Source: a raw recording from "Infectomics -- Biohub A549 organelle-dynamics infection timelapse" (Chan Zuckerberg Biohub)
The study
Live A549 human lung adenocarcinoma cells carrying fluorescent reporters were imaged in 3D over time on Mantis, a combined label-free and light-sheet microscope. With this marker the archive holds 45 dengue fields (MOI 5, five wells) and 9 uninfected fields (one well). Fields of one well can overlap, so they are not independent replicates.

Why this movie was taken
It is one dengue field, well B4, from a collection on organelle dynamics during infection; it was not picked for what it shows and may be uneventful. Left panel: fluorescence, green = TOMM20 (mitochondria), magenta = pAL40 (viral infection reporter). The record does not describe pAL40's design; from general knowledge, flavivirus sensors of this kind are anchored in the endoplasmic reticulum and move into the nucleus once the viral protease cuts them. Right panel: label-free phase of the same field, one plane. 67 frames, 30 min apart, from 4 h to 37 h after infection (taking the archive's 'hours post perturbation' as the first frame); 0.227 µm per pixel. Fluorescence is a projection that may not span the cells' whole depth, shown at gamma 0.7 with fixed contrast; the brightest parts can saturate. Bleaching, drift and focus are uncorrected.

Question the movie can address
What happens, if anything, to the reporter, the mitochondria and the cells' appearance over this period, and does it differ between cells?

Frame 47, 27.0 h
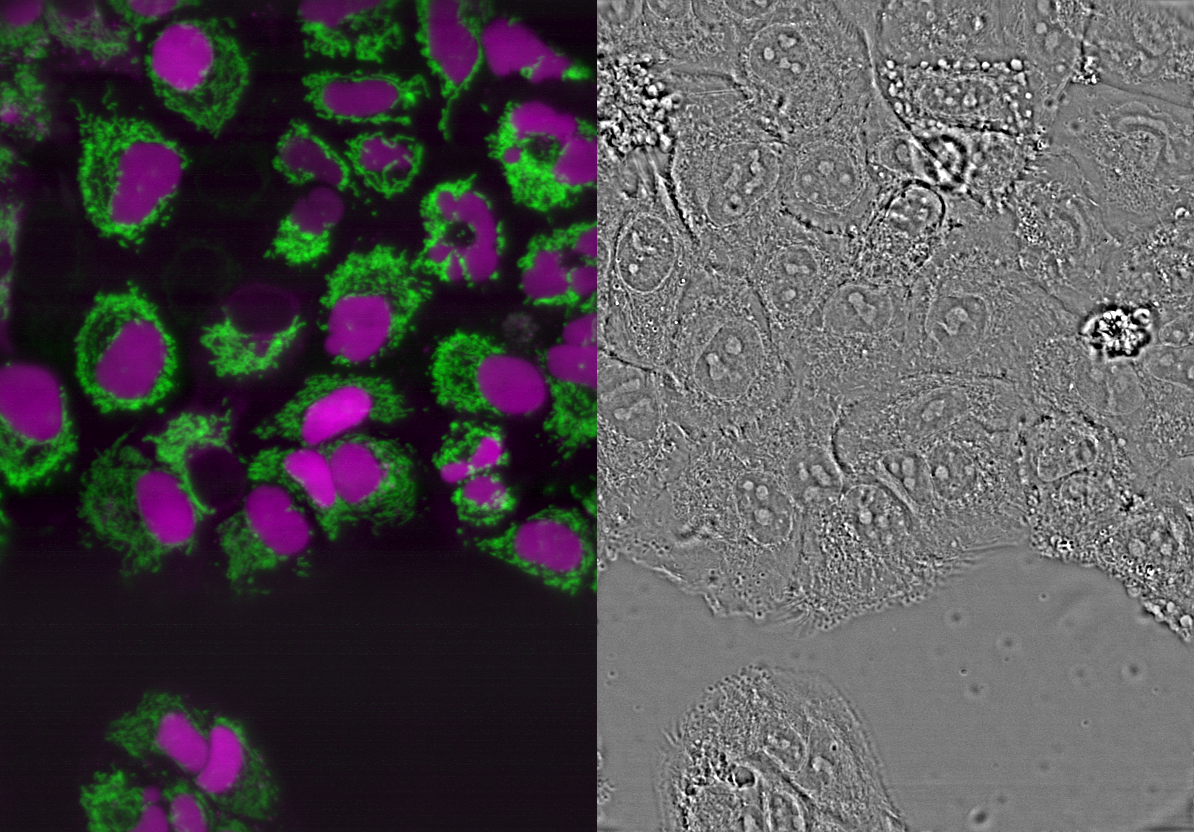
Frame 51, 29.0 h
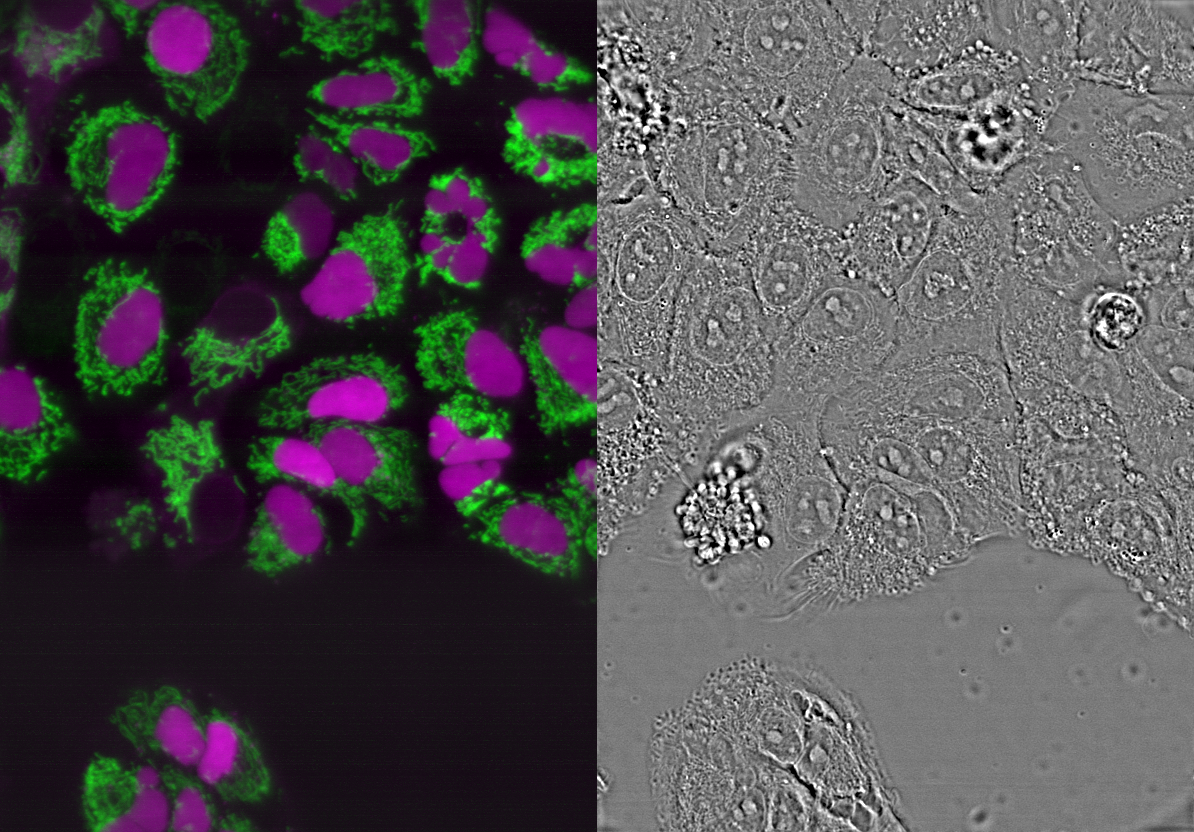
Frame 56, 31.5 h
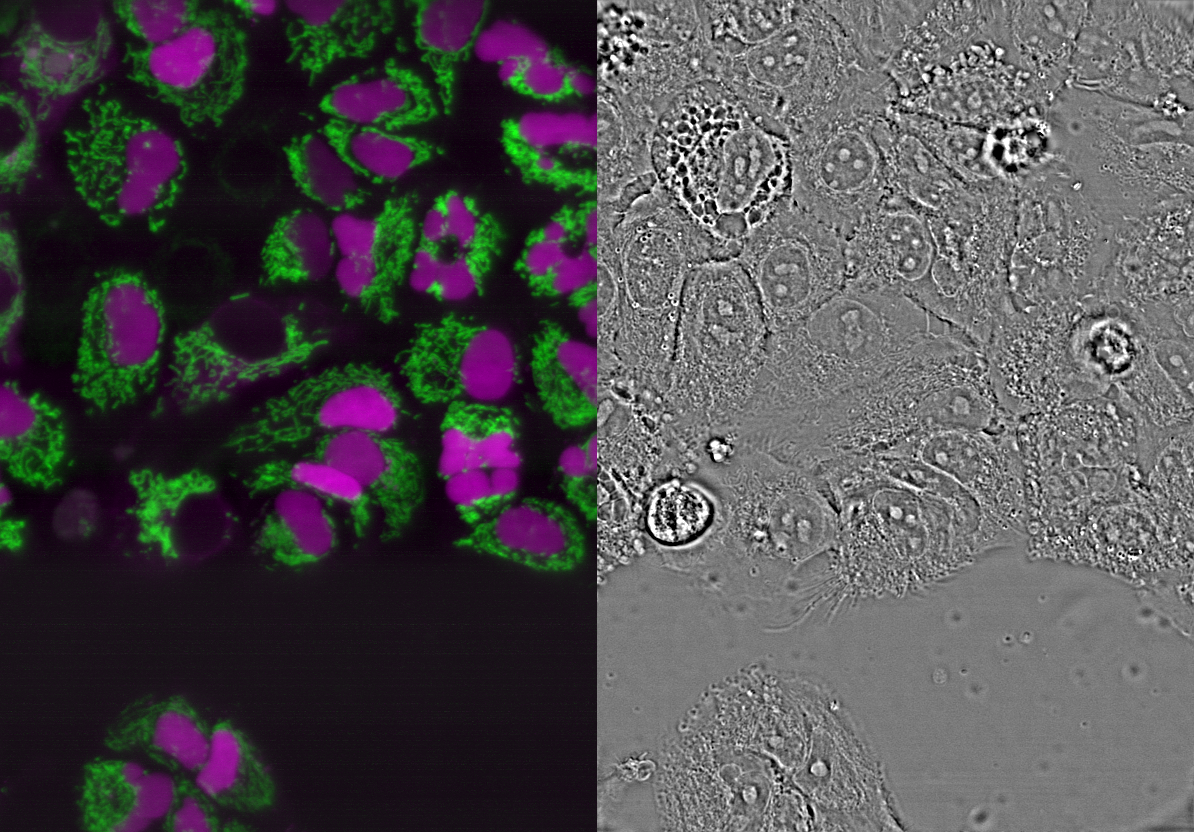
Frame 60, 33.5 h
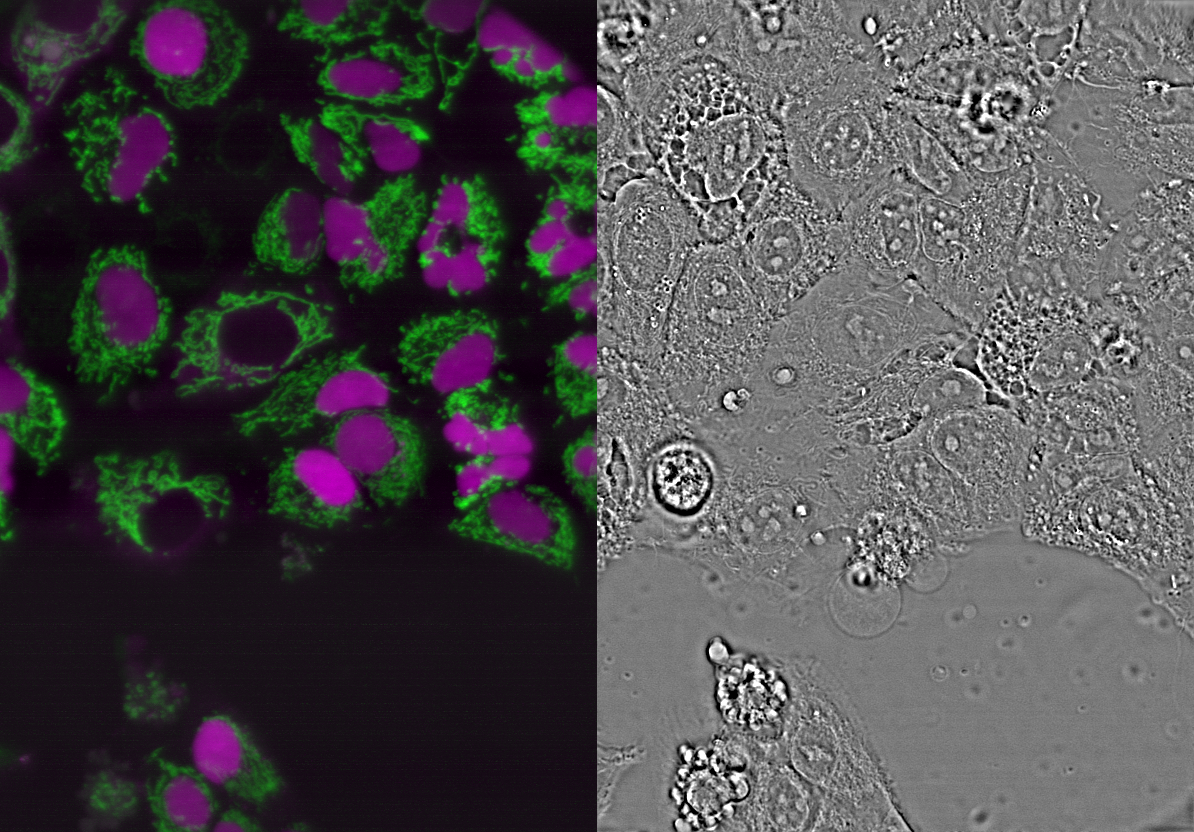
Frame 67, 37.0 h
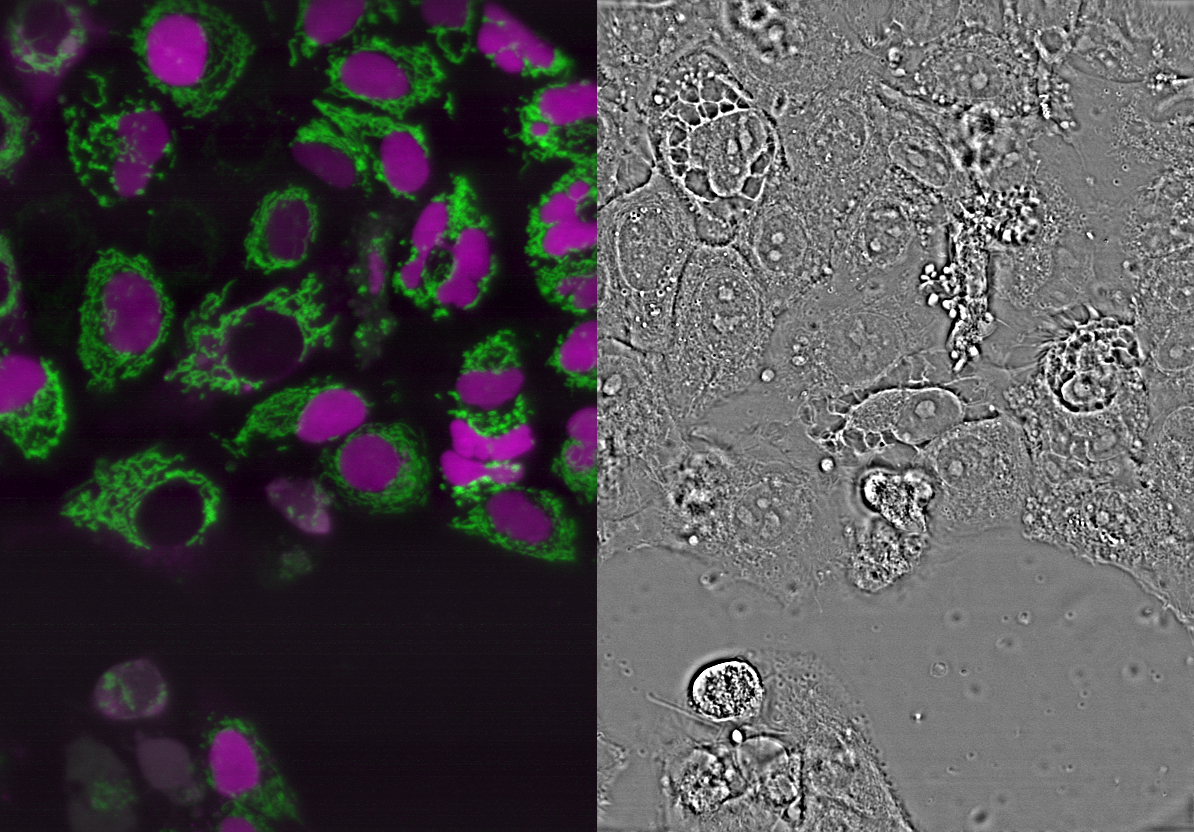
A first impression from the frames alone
Early responders vacuolate massively within about an hour and survive for hours with nuclear reporter retained. Frames: between 30 and 31 h the upper-left responder fills with large vacuoles that indent its nucleus and spread its mitochondria. Over the next 6 h small vacuoles give way to fewer, larger ones, while nuclear pAL40 persists. The lamella daughters, which also responded early, instead collapse within one frame. Established: paraptosis-like vacuolation from swollen ER has been reported for the related Zika virus. Inference: cells of similar response age may take separate vacuolar and collapse routes.

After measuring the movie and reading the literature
Some dengue-infected cells rapidly fill with vacuoles
In all four dengue-infected fields examined, and by eye in neither of two uninfected ones, a minority of lung cells filled with clear bubbles; of eight followed, four still had them when filming ended, two collapsed and two seemed to lose them.

What could not be tested comes first. There is no ER, endolysosome or fluid-phase marker and no mock vehicle, my automated void counters were not specific, and the lamella daughters were not re-tracked. Origin, viral cause and the comparison of death routes are therefore inference.

What is seen: a B4 cell normal at 30.0 h carries scattered small dark voids at 30.5 h and is full of them by 31-31.5 h. Texture around its nucleus roughly doubles in one step and stays high. The voids become fewer and larger and indent the nucleus; mitochondria spread but stay thread-like; nuclear reporter persists while falling. A right-hand cell follows from about 32 h. Only one of the two left-hand cells does this.

The fluorescence is a projection and the phase is one plane. Neither explains the onset: neighbours do not change, and both channels shift together. A single plane could, however, exaggerate apparent clearing.

Cells of this kind appear in 4 of 4 dengue fields, weakest in B3, and in 0 of 2 uninfected fields by eye in sampled frames, both from one well. They are a minority; most reporter-positive cells do not visibly vacuolate. All 6 vacuolated cells that I matched in fluorescence had nuclear reporter.

Of 8 cells followed, 4 stayed vacuolated to the end of filming, with follow-up of only 1.5-6.5 h; 2 collapsed, one 4.5 h and one about 2.5 h after vacuoles appeared; 2, both in A3, appeared to clear. So vacuolation and collapse are not exclusive routes, against the first reader's inference. The clearing is the weakest part. One cell's large peripheral voids may be gaps between cells, its texture did not fully return to baseline, and it probably died about 8 h later. These are examples from non-independent cells, not rates.

The best explanation is late flavivirus cytopathic vacuolation. Zika is known to cause ER-derived massive vacuoles and paraptosis-like death (review opened; myoblasts). Endolysosomal swelling fits these images nearly as well, and visible mitochondrial swelling, expected of classical paraptosis, is absent.

No paper accompanies the record. This is a new case of a known kind. What remains new is dengue in A549, its onset within about an hour in a cell with long-standing reporter signal, and possible clearing in two cells. ER-lumen and fluid-phase markers and blinded counts over all fields would settle it.

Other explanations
1. Endolysosomal/macropinosome swelling, about 30%. For: phase-lucent enlarging vacuoles, filamentous mitochondria. No result here argues against it; needs a fluid-phase tracer.
2. General stress, phototoxicity or seeding differences between wells, about 15%. For: one control well only, no mock. Against: 0/2 control fields with the listed same layout and timing.
3. Extracellular gaps between retracting cells. Unlikely for the B4 main and A4 foam cells, whose voids begin as small spheres within the cytoplasm. It remains open for the large peripheral voids of the first A3 'clearing' cell and spaces beside the right-hand B4 cell, which weakens the recovery claim.
4. Focus/plane or phase-reconstruction artefact, <3% for onset in the main cell (neighbours unchanged, mitochondria displaced in fluorescence). Apparent clearing could partly be voids leaving the single phase plane, about 10%.
5. Separate death routes set by cell history, about 10%: 2/8 collapsed after vacuolating, and matched reporter-age comparison is missing.

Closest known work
Nearest opened: PMC6971992 (passages), review: time-lapse and EM of Zika-infected cells show extensive ER-derived vacuoles ending in paraptosis-like death (citing Monel 2017, not opened). Same: flavivirus, massive vacuoles, death. Different: Zika; no clearing described in the passages read.
PMC7508361 (opened, passages): Zika in human myoblasts, vacuolation with caspase-independent death.
PMC9555206 (abstract only): heparin inhibits Zika-induced vacuoles in neural progenitors.
PMC8121593 (abstract only): dengue exposure vacuolates blood monocytic phagocytes, without measured replication.
PMC2045667 (abstract only): dengue triggers the unfolded protein response in A549; no vacuoles in the abstract.
PMC9267113 (abstract only): methuosis in A549, drug-induced.
PMC11581322 (abstract only): transient vacuolation by BK polyomavirus, an unrelated virus.
Left as new: dengue in A549, single-cell timing against a reporter, and a possible clearing in 2 cells.

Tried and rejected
Void counter 1 gave no output, then failed on the visible positive control: discarded. Detector 2 placed its maximum on the main cell (B4 frame 67) but was not specific: highest local values B4 53, A4 52, B3 54, A3 48, controls 41 and 40, and A3 and B3 maxima were not verified as vacuoles. Total dark-spot counts rose about 2.3-2.9-fold in dengue fields (B4 325 to 734, A3 229 to 662, A4 329 to 819, B3 296 to 777) against 371 to 476 and 317 to 491 in controls, but corpses and debris contribute, so they are not vacuole counts.
Control texture at A2_001000 lower right was inspected: granular cytoplasm, not foam. Nuclear tracking back in time failed before about frame 29 for B4 right and at frames 17 and 25 for A4 lower, and early A4 top-left values are doubtful, so no onset is claimed for these. B4 right ring SD is already 25.5 at frame 45, before its foam, probably from the nearby corpse, and is not used.

